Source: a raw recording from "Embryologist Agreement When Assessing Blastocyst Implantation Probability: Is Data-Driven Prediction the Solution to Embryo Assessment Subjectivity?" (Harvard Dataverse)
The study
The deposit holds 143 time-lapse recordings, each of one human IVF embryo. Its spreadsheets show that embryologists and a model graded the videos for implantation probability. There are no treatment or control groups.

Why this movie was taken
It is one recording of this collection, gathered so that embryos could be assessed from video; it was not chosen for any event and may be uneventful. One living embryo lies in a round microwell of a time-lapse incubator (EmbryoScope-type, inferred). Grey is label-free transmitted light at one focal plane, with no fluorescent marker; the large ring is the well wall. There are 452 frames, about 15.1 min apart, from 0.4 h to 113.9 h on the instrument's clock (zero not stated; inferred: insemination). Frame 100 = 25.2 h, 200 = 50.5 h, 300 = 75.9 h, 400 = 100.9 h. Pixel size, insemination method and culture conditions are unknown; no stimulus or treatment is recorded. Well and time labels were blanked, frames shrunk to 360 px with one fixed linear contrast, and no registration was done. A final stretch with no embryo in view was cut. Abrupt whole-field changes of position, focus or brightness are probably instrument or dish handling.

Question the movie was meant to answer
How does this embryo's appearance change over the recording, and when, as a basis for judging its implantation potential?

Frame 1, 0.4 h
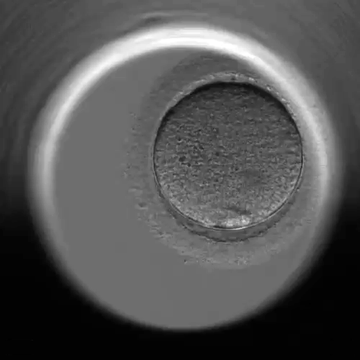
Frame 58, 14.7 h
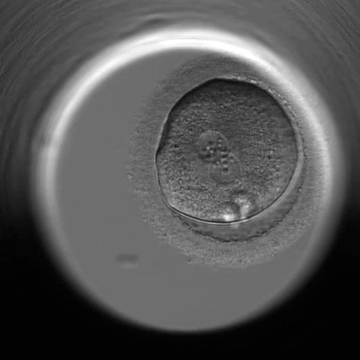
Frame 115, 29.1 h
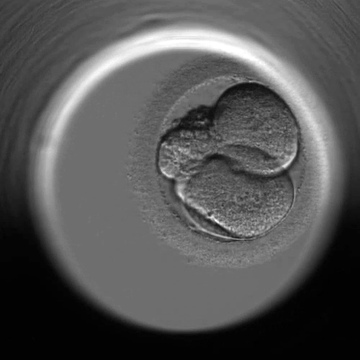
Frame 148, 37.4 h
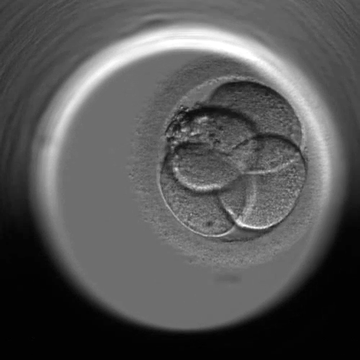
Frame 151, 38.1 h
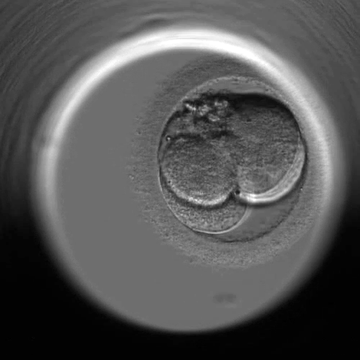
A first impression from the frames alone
The zygote's flattened cortex foreshadows where fragments and the large bleb emerge. Seen: from about 13.2 h to 23.0 h the zygote keeps one flat facet ending in a corner against the zona. A flattened edge and crescent gap remain on that side at 26.3 h. After cleavage, the fragments and large granular lobe lie in about the same sector at 29.1 h. The notes describe the flattening and the fragmentation but do not connect them. Inference: a locally stiff, weak or zona-tethered cortex may exist more than 10 h before fragmentation and fix its site. Alternatively, the facet may only leave perivitelline room, or the furrow may end there by chance.

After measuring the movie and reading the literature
Egg's flat side and later fragments: probably coincidence
One side of this fertilised human egg was flattened for about half a day and fragments later appeared on the same side, but the egg became smooth about two hours before dividing, the fragments came out at one end of the dividing groove, and two of three other embryos did not show the match.

The claim that the facet predicts fragment position fails the test available here: it holds clearly in 1 of 4 embryos, and the pooled angular match is no better than random (mean 69 against 68 degrees, P = 0.51, a check, hand-read angles). The tests of mechanism, live actin and myosin imaging and all 143 recordings, could not be run.

A human zygote often changes shape while its pronuclei are present, rounds up for mitosis, then divides. Here the facet itself is real. Outline curvature falls to about 0.2 of a circle's value near 190-201 degrees, with corners near 135 and 260 degrees, for roughly frames 44-94. There is also a second, shorter flat. A granule beside the facet keeps its angle to frame 103, so the cell did not rotate in the image plane. The first fragments lie at 202-215 degrees, within about 12 degrees of the facet. These facts favour the first reader.

One link in the story is wrong. The facet does not persist to 26.3 h. It relaxes as the pronuclei fade, and the outline is smooth for about 2 h. The flattened edge and gap at 26.3 h are new: they are the start of the cleavage furrow, a cusp one frame later, where fragments emerge at frames 106-107. The widest gap before division was on another side.

In VBEF_1426 and TGNE_195 the flat lies under the polar bodies and fragments appear about 120 and 136 degrees away. DYYX_1031 has several facets, so its 13 degree match says little. In 4 of 4 embryos the first fragments appear at a furrow end, by eye and unblinded.

The best account, inferred, is interphase distortion, mitotic rounding, then furrow-associated fragmentation. The match here is chance or a shared cause, such as the slightly oval zona (aspect 1.11), though neither the zona axis nor the pronuclear axis predicts this furrow closely. A random fragment patch would match one of the two flats 13-47% of the time, depending on its width. A cortical mark surviving rounding is not excluded.

A side idea, that fragments avoid the polar-body end of the furrow, fits 3 of 3 other movies, but here the putative polar bodies move toward the fragments.

Every frame was kept, so excerpting did not create this, but a single focal plane makes all angles projections.

The record does not mention the phenomenon; the journal paper was not found. The nearest opened paper, PMC8713988, already describes distortion and rounding of zygotes, mainly in mouse. Little is left as new.

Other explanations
1. Stiff, weak or tethered cortex at the facet fixes the fragment site (about 10%). For: same sector, no in-plane rotation; thin strands between cell and zona near 180 deg at f107-108. Against: the facet relaxes; strands are seen only after the cell retracts and lie below the main fragments; 2 of 3 other movies mismatch. The needed tests (F-actin and myosin imaging, all 143 recordings) could not be run.

2. The facet leaves perivitelline room for fragments (about 5%). Against: the facet side lies at or near the zona and the widest gap is opposite; the left gap opens only with the furrow.

3. Fragments favour the furrow end farther from the polar bodies (about 10%; compatible with the main explanation). For: 3 of 3 other movies by eye (far/near 135/50, 145/15, 150/5 deg). Against: in the main movie the putative polar bodies move toward the fragment side at f105-106, so it does not clearly fit; DYYX also has small fragments at the near end; noticed afterwards.

4. Some bright material in the main movie's fragment cluster is displaced polar bodies (cannot tell). For: a check. Against: the granular lobe at f112 is far larger than the bright bodies.

5. Focus, drift or splice artefact (<3%). Against: facet smooth over about 50 frames; granule tracked through.

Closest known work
Nearest opened: PMC8713988, Graham et al. 2021, Dynamic shapes of the zygote and two-cell mouse and human. Same: zygotes distort in interphase and round up around pronuclear envelope breakdown; sub-zona space is redistributed at cytokinesis; zona slightly oval (mean ratio 1.06-1.09); similar changes seen sporadically in human zygotes with abnormal pronuclear number. Different: mainly mouse; no link from distortion to fragment site in the passages read. Left as new: only a two-pronucleus human example of the shape cycle, and a facet-fragment match that does not hold up.

PMC11092204 (opened in part), systematic review of fragmentation. Same: fragments as bleb-elaborations of the membrane; abnormal cytokinesis a proposed cause. Different: no zygote facet as predictor of site in the passages read.

PMC13221487 (opened in part), cleavage plane, pronuclear and polar axis alignment versus live birth. Same: zygote geometry from time-lapse. Different: fragmentation not included as a confounder; no facets in the passages read.

PMC11989818 (opened in part), second polar body behaviour. Related only.

PMC6814755 (not opened), primate cleavage axes: a lead only.

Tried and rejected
Automatic texture profile for fragment angle: failed on the main movie, where fragments are plainly visible, so hand-read points were used. Automatic outline of DYYX: leaked around the polar bodies and dark top; its curvature was discarded. First polar unwrap: wrong centre, discarded. VBEF and TGNE curvature extremes are partly contaminated by polar bodies and a VBEF focus change near f77-80, so their facets were judged from views. Polar-body-far rule: lowered after a check showed the main movie's putative polar bodies moving toward the fragment side. The furrow-end P value in a check was not used, because furrow and fragment angles were read together.

